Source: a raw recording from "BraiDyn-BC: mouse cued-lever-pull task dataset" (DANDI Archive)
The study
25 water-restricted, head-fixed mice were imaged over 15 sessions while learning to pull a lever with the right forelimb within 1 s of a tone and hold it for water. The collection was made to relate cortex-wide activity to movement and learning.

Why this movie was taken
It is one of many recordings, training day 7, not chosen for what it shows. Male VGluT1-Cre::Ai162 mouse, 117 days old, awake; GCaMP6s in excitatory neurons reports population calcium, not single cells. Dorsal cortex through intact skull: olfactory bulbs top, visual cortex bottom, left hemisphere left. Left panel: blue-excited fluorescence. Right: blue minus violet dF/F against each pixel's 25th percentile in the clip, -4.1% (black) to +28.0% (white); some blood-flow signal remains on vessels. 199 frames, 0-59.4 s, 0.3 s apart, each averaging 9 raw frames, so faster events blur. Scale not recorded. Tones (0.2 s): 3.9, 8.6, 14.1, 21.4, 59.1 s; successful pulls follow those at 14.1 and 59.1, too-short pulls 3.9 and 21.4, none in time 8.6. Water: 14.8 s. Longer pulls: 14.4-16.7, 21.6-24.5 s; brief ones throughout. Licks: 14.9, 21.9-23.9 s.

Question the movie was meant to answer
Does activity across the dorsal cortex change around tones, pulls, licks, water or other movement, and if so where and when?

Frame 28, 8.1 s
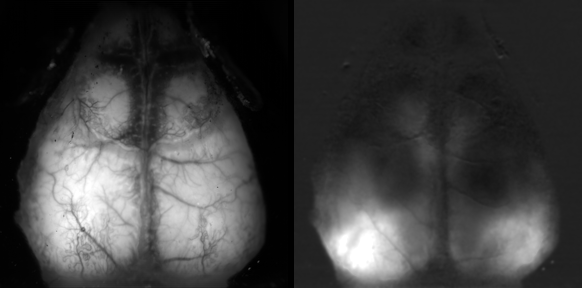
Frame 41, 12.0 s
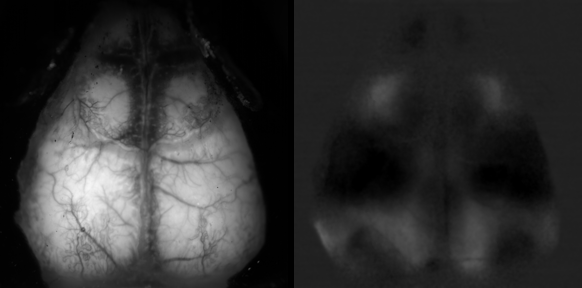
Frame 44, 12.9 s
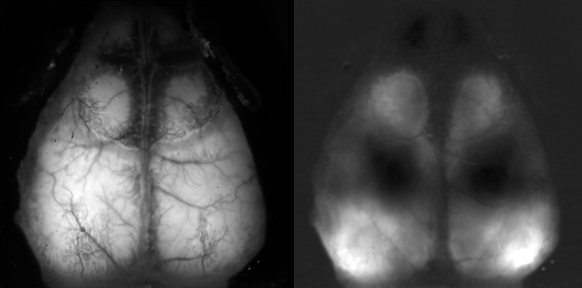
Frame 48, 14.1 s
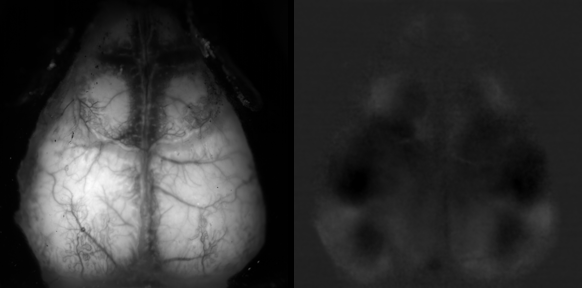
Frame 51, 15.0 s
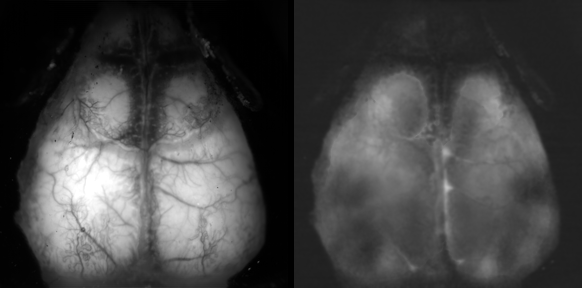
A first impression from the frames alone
A visual core goes dark before its rim as several bursts end. Seen: at 12.9 s visual cortex is broadly bright; by 13.5 s a round paired core is dimmer than a surrounding rim, still visible at 14.1 s. A similar core appears at 52.5 s (clearer on the left) and 54.3 s (both sides). Inference: primary visual cortex may stop firing earlier than higher visual areas, be actively suppressed, or have a larger delayed blood-volume response. The discrete shape at a repeated position argues for an area boundary rather than random patchiness.

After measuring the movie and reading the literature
Center of visual cortex sometimes darkens after bursts
In one minute of recording from one awake mouse, a round central patch of visual cortex on both sides dipped below its surroundings after 5 of 11 bursts of activity; the cause and the exact visual area are untested.

The tests that would name the area and cause could not be run here: no retinotopic map, violet movie, full-rate data, eye video or spikes. What follows is a pattern in one mouse.

Visual cortex of this awake mouse shows large bursts. After 5 of 11 in this clip, a round central patch dipped at least 1.5% below its surroundings on both sides; two dipped on the right only and four on neither. The five form three episodes. After the 12.9 s burst the left core fell from 20.8% to -1.0% in 1.2 s while the rim fell from 17.0% to 1.6%; dark cores recur at 52.5 and 54.3 s.

Several measurements narrow this. In 2 of the 5 cases the core was already dark on both sides before the burst. The right core was not below the ring at 13.5 s. Shift tests are weak (p = 0.04 and 0.06) and the map-wide test fails (p = 0.26). The same mouse at rest shows both-sided dips after 2 of 13 bursts and on day 1 after 1 of 4, where dips were rarer after bursts than elsewhere. Three other mice show no significant effect at these unregistered positions.

Processing could contribute but is unlikely to create the whole pattern. Averaging 9 frames blurs decay, subtraction of violet at a fixed weight can leave blood signal, the baseline comes from a one-minute excerpt, and widefield light mixes depths and neighbours. The core is nonetheless visible in blue alone, and at five left frames inferred violet differs by only -0.2 to +0.3. At left frames 105-106 and right frames 124-125 violet does contribute. Saturation and repeated frames do not explain it.

The core sits inside one functional visual domain, wrapped by crescents. My landmark estimate places it in lateral primary visual cortex, but the medial rim may be primary visual cortex too. Darkness and eye sealing make visual input less likely. Core leads rim slightly in all three clips of this mouse, which fits faster dynamics in a lower area, yet left autocorrelations are nearly equal.

The source passages read do not report it. The nearest paper opened describes bilateral ongoing activity that differs in monocular V1; only the intermittent dark core remains as new. I score it a modest new case of a known kind; suppression is unproven.

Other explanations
1. Faster dynamics of the core region, about 20%. For: core leads rim at 0.3 s in 6 of 6 hemisphere-clips of this mouse (for example 0.68 against 0.62 left and 0.68 against 0.55 right here), and core autocorrelation at 0.6 s is lower on the right here (0.29 against 0.37) and on the left on day 1 (0.45 against 0.56). Spiking timescales are known to lengthen up the hierarchy. Against: nearly equal on the left here (0.36, 0.38), not shorter at rest (0.15, 0.14; 0.25, 0.16), no clear lead in the 3 other mice, and lagged regression leaves -2.1 to -2.9 unexplained at left frames 47, 48, 176, 183.

2. Blood volume or imperfect correction, about 15%. Against: at left frames 47, 48, 175, 176, 182 inferred violet core-rim difference is -0.2 to +0.3 while blue is -2.3 to -3.7, and violet maps lack the round core. For: at left frames 105-106 violet was +0.7 and +1.0, so subtraction deepened the dip (blue only -2.4, -1.3); at right frames 124-125 violet was -1.6 and -1.0; corrected and violet contrasts are negatively correlated (-0.17 left, -0.47 right). Violet was inferred from a gamma-coded 8-bit panel.

3. Eye movement, blink or arousal, about 10%, untested. Arousal can depolarise then hyperpolarise V1.

4. Per-pixel baseline from a one-minute excerpt, or interictal-like bursts, about 5% together. Baseline offset is fixed while contrast changes within 1 s. The authors report no aberrant short large events; not tested here.

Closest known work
Nearest: PMC6510533 (opened, passages). Same: ongoing activity in awake mice is largely bilateral and differs in monocular V1. Differs: a dark core after bursts is not described in the passages read; that intermittent pattern is what is left as new, in one mouse.
PMC5883328 (opened, passages): arousal depolarises then hyperpolarises V1, only hyperpolarises LM. Differs: voltage, filters tied to running and pupil.
PMC11373856 (opened, passages): spontaneous spiking timescales increase from V1 up the hierarchy. Differs: single-unit spikes, no spatial core.
PMC12894671 (opened, passages): spontaneous 5-Hz bouts in V1 and retrosplenial cortex. Differs: sub-second rhythm, not resolved here.
PMC5550430 (opened, passages): drug-induced interictal events start in V1 and homotopic spots. Differs: induced epileptiform activity.
PMC9534749, PMC10506534 (not opened, abstracts only): saccade responses in visual cortex.

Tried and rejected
Spatial ICA figures were unreadable and not used. The first scan script returned no output and was rerun at lower resolution. A fraction-remaining map at +0.6 s showed no clean core in the event average. Scaled or lagged copies of the rim did not explain the left dip; right residuals were mixed (-0.6, -0.9, -0.6, -2.7, +0.1, -2.3 at frames 47, 48, 106, 125, 176, 183). Cores were hand-placed after viewing; the 11-burst list and the 9-burst test list differ; the -1.5 cut-off was chosen after seeing the traces; the chance rate of both-sided dips was not tested. All p values are exploratory and uncorrected. The automatic minimum search sometimes locked onto the cortex edge.

